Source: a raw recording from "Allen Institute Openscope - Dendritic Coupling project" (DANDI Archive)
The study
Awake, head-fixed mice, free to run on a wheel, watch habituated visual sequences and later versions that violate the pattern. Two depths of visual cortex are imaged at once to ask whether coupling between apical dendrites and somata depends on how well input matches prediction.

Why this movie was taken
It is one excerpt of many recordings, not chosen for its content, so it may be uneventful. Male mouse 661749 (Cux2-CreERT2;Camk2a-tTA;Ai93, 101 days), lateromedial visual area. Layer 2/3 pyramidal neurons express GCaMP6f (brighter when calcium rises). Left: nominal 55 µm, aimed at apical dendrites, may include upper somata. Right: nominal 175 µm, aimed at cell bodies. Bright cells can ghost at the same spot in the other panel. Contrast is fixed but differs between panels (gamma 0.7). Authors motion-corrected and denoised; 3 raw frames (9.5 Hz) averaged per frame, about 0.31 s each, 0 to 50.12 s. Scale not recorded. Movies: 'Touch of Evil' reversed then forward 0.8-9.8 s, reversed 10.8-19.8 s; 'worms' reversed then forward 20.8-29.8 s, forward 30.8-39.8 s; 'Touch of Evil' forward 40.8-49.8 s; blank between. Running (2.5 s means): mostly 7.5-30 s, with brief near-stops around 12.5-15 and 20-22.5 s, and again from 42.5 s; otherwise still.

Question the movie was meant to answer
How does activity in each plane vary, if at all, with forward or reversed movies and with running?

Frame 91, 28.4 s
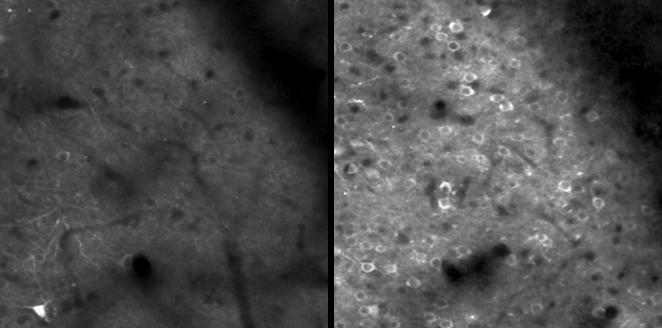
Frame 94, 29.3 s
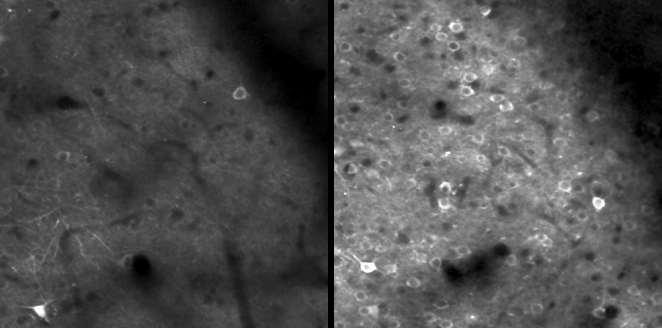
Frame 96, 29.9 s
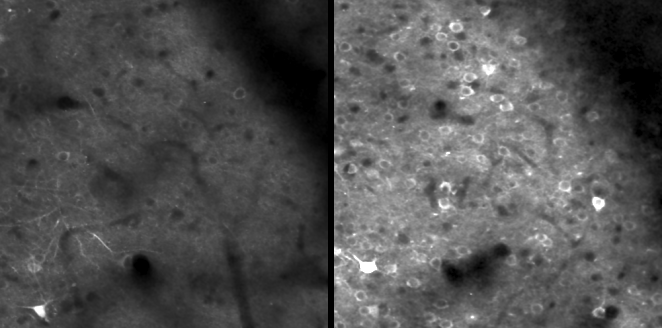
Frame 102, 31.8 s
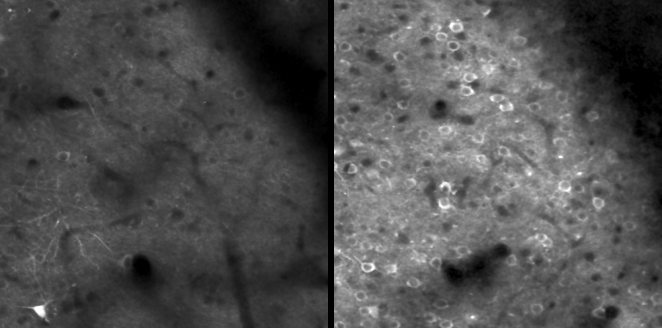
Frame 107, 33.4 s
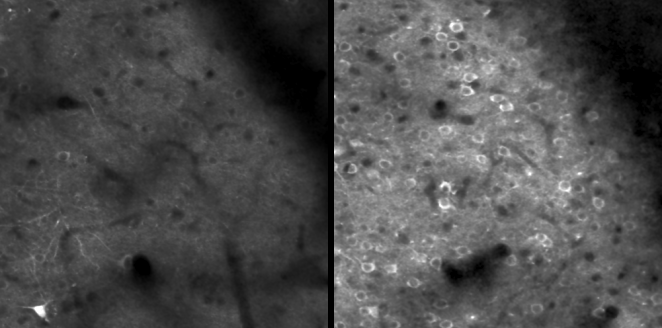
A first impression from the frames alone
The shallow soma that fires twice may be the parent, or a follower, of the recurring beaded axon. Seen: the two strongest episodes of the deep beaded set (28.4 and 47.0 s) are each followed within about 0.3-0.6 s by firing of the same shallow soma (rising from 29.0 and 47.3 s), its only two clear events in the notes and sampled frames. The two shallow points that light up with the deep set lie on opposite sides of this soma. The weaker 18.3 s episode has the points but no visible somatic event. Established: layer 2/3 axons collateralise widely, and thin boutons can show large, fast calcium signals with few spikes while somatic GCaMP6f can miss single spikes. Inference: this soma could be the parent, with boutons reporting the first spikes before the soma becomes visible, or it could be driven by that axon or share its input. The earlier notes placed the parent outside the view. With two pairings, chance remains possible.

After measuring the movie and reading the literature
Shallow cell is not the beaded axon's source
A shallow nerve cell fired about half a second after a fine beaded fibre lit up in two of three episodes, but the cell's bursts added nothing measurable to the fibre's signal, such a coincidence is about what chance gives among the other active cells, and 19 days later what look like the same two fibre spots were active while the cell stayed quiet.

The tests that would decide this outright, tracing the arbor, stimulating the soma, and a full-session event average, cannot be run on a 50 s excerpt. The tests that could be run came out against the parent idea.

What is seen: a shallow layer 2/3 soma in lateromedial visual cortex has two large calcium events. A beaded fibre set in the deep plane lights three times, with two shallow points lighting each time (3 of 3), plausibly boutons of the same fibre. In 2 of 3 episodes the soma follows by about 0.63 s. The points lie on the same side of the soma, not on opposite sides, and a small somatic rise comes before the first fibre episode. Crosstalk and clipping do not explain the sequence, though averaging to 0.31 s hides finer order.

A parent's burst should raise its own boutons. The strand signal alone predicts the three unclipped points well (R2 0.83-0.89), and adding the soma improves none by more than 0.002. The strands collapse as the soma peaks. One point does peak with the soma in episode 3, and two decay more slowly when it fires, but the strand-only model covers this.

Coincidence is not rare here. Of 123 sites outside the fibre zone, 1.7 should jump after both strong episodes by chance, and 2 do. Against this, the soma's jumps are the largest of all, and only 0.16 sites would be expected at the highest threshold. I therefore keep 8% for an input shared by this pair.

On the later day, 19 days on, the ringed soma is in the plane, and spots sit at both predicted positions. They co-vary (r=0.78; 0 of 3000 random displacements of the pair matched as well), yet the soma rises in 0 of 4 peaks of the brighter point. Three of those four peaks are slow, so z-motion may contribute, and identity across days is inferred. The deep strands were not re-found.

Being driven by the fibre is also unlikely: the lag is much longer than a synaptic delay (established knowledge). The best account is two separate cells. Why they coincide is untested; all three episodes lie in running bins, but speed is known only as 2.5 s means.

The nearest paper opened, PMC8060029, already shows that somatic imaging misses many single spikes in this mouse line, so a fibre without a visible active parent is ordinary. The sister OpenScope papers, searched by keyword, do not report this pairing. The claim covers one soma and one fibre set in one mouse.

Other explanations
1. Soma is the parent, boutons report the first spikes (about 3%). For: order in 2 of 3 episodes; single spikes are often missed in Cux2 GCaMP6f somata (PMC8060029). Against: soma bursts add nothing to 3 of 3 points, strands collapse during the burst, 0 of 4 later-day P1 peaks have a somatic rise. Needs conduction failure in bursts or a wrong match across days.
2. Soma is driven by this axon (about 4%). For: two equal lags. Against: 0.63 s is far beyond a synaptic delay (established knowledge), no large event after episode 1, 0 of 4 on the later day.
3. Input shared specifically by this pair (about 8%). For: largest non-fibre jumps in both windows, small rises near episodes 1 and 2. Against: number of co-jumping sites equals chance at threshold 25; not seen on the later day.
4. Crosstalk, motion, clipping or denoising (<1%): see artefacts.
5. The deep set is several fibres or partly dendrite: open. Points decay more slowly than strands; it does not help the parent claim.

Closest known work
PMC8060029 (opened), nearest: spikes against fluorescence in L2/3 cells including this mouse line; 1-AP detection 0.40 in Cux2-f at high resolution, often <10% in population-like images. Same: a soma can look silent while spiking. Differs: no axons; V1, anaesthetised; large bursts would be seen. Nothing new is left beyond this one excluded pairing.
PMC6664352 (opened): review; boutons give reliable calcium transients per spike, graded with stimulation. Same: makes a missing bouton response to a burst evidence against parenthood. Differs: not a soma with its own axon in this setting.
PMC5792425 (opened): boutons re-found over days in mouse visual cortex L2/3. Same: persistence. Differs: structural imaging, no parent test.
PMC8821665 (abstract only): L2/3 barrel-cortex cells have extensive local axons, so a local parent is plausible in general.
PMC10192216 and PMC10860604 (opened): same programme, somata and dendrites.

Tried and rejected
Circular shift of the soma onsets (4/160 = 0.025) and a running-restricted estimate (0.016) look significant but are post hoc for one chosen soma; the across-site count is the fairer test and gives chance (hypergeometric P(>=2)=0.58 on an earlier site list; expected 1.7, seen 2). The first automatic onset list mis-timed the soma's first event and was replaced. P1's map in the deep panel of rec_15985324 found no convincing partner (max 0.76, diffuse). A punctum match alone is weak for P2 (about 11% by dense faint spots) and about 1% for one as bright as P1; co-activity carries the match. rec_15985252 dropped for plane mismatch. Not run: full-session 9.5 Hz event average, stack tracing, stimulation of the soma; none is possible with this excerpt.

